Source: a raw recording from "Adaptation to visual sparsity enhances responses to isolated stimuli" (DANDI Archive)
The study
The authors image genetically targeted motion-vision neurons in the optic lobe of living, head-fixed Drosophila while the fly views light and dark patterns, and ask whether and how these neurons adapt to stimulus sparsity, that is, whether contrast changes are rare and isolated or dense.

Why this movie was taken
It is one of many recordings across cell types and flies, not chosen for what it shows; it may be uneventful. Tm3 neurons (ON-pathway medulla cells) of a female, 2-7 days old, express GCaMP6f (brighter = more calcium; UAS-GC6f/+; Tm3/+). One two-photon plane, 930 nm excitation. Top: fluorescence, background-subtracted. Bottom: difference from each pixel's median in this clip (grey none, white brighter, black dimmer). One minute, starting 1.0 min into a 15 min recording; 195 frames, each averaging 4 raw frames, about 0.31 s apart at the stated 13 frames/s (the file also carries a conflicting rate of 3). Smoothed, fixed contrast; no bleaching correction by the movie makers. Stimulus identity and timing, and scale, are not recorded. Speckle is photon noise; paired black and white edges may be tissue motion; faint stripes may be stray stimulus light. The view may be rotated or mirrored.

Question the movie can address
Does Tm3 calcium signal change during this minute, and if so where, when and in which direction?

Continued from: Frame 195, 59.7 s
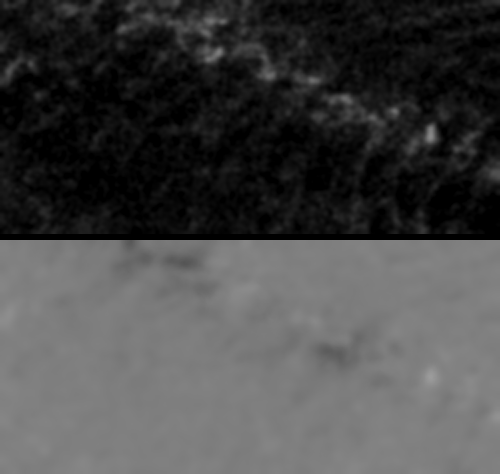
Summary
Tm3 neurons relay light increments through the medulla's retinotopic columns. From other work, brightening relieves L1's glutamatergic inhibition, though GABA receptors also contribute (PMC6845231); Tm3 depolarises, calcium enters, and its output helps drive T4 (PMC5435463). GCaMP6f reports this with a lag.

Here neighbouring columns repeatedly gained calcium, and after the two waves lost most of it within about 1 s. After weak early fluctuations, activity crossed the band from beyond the first end to the outermost arbor (9.5 to 11.1 s). It later returned in the opposite order, from the far columns at 20.0 s to beyond the first end by 21.5 s. Light edges crossing the visual field probably drove both waves; another fly's Tm3 recording shows similar sweeps about every 6 s, mostly alternating in direction, as a stimulus schedule would produce. Broader rises followed at 29.8 and 39.7 s, a first-end branch and the outermost arbor rose strongly between them, and a third burst at 37.5 to 38.2 s reached both ends before the middle. Deeper branches often changed with the band, suggesting whole columns were recruited. From about 41.8 s the array stayed mostly low, broken by small local rises and a weak far and middle rise at 55 to 56 s.

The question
The movie clearly shows that Tm3 calcium signal changes, mainly as transient increases. The strongest evidence is the far columns at 20.3 s and the first-end arbors at 21.2 s, compared with the quiet array at 37.2 s. The two waves, the third burst and the broader rises give the locations and times above. Decreases below median are smaller, up to about 65%: in the patch and far spots at 37.2 s, and in the first-end arbors and patch late in the minute. Their cause is unclear, since focus drift, tissue shift, bleaching and raised medians could contribute. The wider question of adaptation is not answered, because stimulus timing is missing and many of the strongest responses saturate the display.

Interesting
1. The same columns were recruited in both orders at nearly the same pace, crossing the band in about 1.4 to 1.6 s each way, as edges of similar speed and little direction selectivity in Tm3 would produce. The reversal and similar pace are fairly certain. The outermost arbor gained about twice as much when it was entered first, for unknown reasons. Receptive-field mapping, logged edges and faster imaging would test this.

2. The same neurites lost calcium differently after different bursts: beyond the first end they halved their gain in about 0.4 s after the return wave, but held about twice their median for more than 1 s after the third burst. Continuing input seems likelier than fixed clearance rates, with moderate confidence. Brief flashes, unsaturated raw traces and voltage imaging would separate them.

3. The low state after about 41.8 s far outlasted burst decay and was deepest in the first-end arbors, yet the patch rose out of it at 55.7 s. It could mean less light-increment drive, steady L1 inhibition, or drift. Confidence in the cause is low. A calcium-insensitive reference marker, stimulus logs and L1 silencing would help.

